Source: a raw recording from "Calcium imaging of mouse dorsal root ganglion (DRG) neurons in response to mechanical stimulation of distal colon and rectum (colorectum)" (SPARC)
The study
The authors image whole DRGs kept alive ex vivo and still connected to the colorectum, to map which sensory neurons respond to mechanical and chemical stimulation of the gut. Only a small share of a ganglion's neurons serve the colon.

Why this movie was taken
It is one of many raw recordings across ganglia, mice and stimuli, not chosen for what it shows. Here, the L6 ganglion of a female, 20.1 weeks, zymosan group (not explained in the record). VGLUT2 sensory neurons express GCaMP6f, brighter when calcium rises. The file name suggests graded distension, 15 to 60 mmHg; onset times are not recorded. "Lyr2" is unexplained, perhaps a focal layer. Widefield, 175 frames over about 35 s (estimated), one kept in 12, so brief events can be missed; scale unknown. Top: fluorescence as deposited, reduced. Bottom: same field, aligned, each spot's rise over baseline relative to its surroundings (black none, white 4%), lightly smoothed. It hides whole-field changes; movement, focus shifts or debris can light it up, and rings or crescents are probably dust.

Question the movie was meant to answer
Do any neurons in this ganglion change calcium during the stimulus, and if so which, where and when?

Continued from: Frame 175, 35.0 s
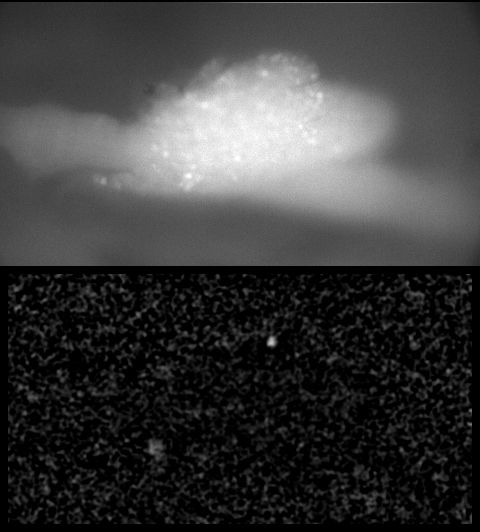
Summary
Colorectal afferents have their somata in this ganglion and their endings in the gut wall. Stretch is known to trigger spikes that can invade the soma, admit calcium and brighten GCaMP6f. Here most somata stayed quiet. One lower-edge neuron rose weakly and twice between about 3.2 and 6 s, before anything moved. The ganglion was then displaced four times, each time further and held for 4–5 s: about 6.4–10.8, 12.7–17.3, 18.9–23.9 and 25.5–30.3 s. Two upper-lobe neurons responded to every displacement within a few tenths of a second. The trunk-side cell faded during each hold, while the central cell stayed raised longer, until release in the first two rounds. An outer neighbour of the central cell rose around the third release, dimmed during the fourth hold and was still active at 35.0 s. A small soma beyond the trunk-side cell was weakly active from about 11 to 17 s and more clearly after 29 s. A mid-ganglion soma was active from about 30.7 to 34 s, after the fourth release, and a lower-edge haze appeared from 32.4 s.

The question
Yes for at least two neurons, and probably for six. The strongest evidence comes from 6.8–8.0, 13.7–14.3, 19.9–21.3 and 26.6–28.2 s, when the central and trunk-side somata were active together while nearby bright somata stayed flat. The displacements probably report the stimulus: a related published protocol used 15, 30, 45 and 60 mmHg in 5-second steps (PMC6513768), and other distension recordings of this ganglion shift on nearly the same schedule, whereas a shear recording does not. Distension is therefore the likely drive for the pair, which seem to have low thresholds because they answered the first step. Two somata in matching positions also responded in the shear recording from the same layer, which would make them muscular-mucosal afferents in that study's scheme, if they are the same cells. The outer, small and mid-ganglion cells were active mainly around or after release, and the lower-edge cell before any step, so their drive is unproven. A weak rise at the lobe's edge near 8–9 s and the late haze are unresolved; the spots at 25.9 s are probably displacement. Actual pressures were not recorded here.

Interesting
First, the two repeat responders share a stimulus but adapt differently: the trunk-side cell faded during each hold, while the central cell plateaued, reloaded or peaked late. Neither response grew as the displacement grew, although the display scale saturated in the central cell. Confidence in the difference is high, and in adaptation as its cause moderate. Record spikes from each axon during pressure steps while imaging its soma.

Second, several cells were active around or after release rather than during stretch. They could sense wall recoil or fluid leaving the lumen, be left excitable by strong stretch, or fire spontaneously. Rhythmic contraction is less likely if nifedipine was in the bath, as in the related protocol (PMC6513768). Confidence in the timing is moderate, and low in its cause. Repeat single steps of varied length, and compare fast with slow release.

Third, four responders lie close together, and near 24 s activity passed between two neighbours. They could share a target or interact. After colonic inflammation, gap-junction coupling between satellite glia rises several-fold, and coupling between neurons also increases (PMC4602093). Confidence in the clustering is moderate, and in interaction low. Trace the cells retrogradely from the colorectum, then test gap-junction blockers.

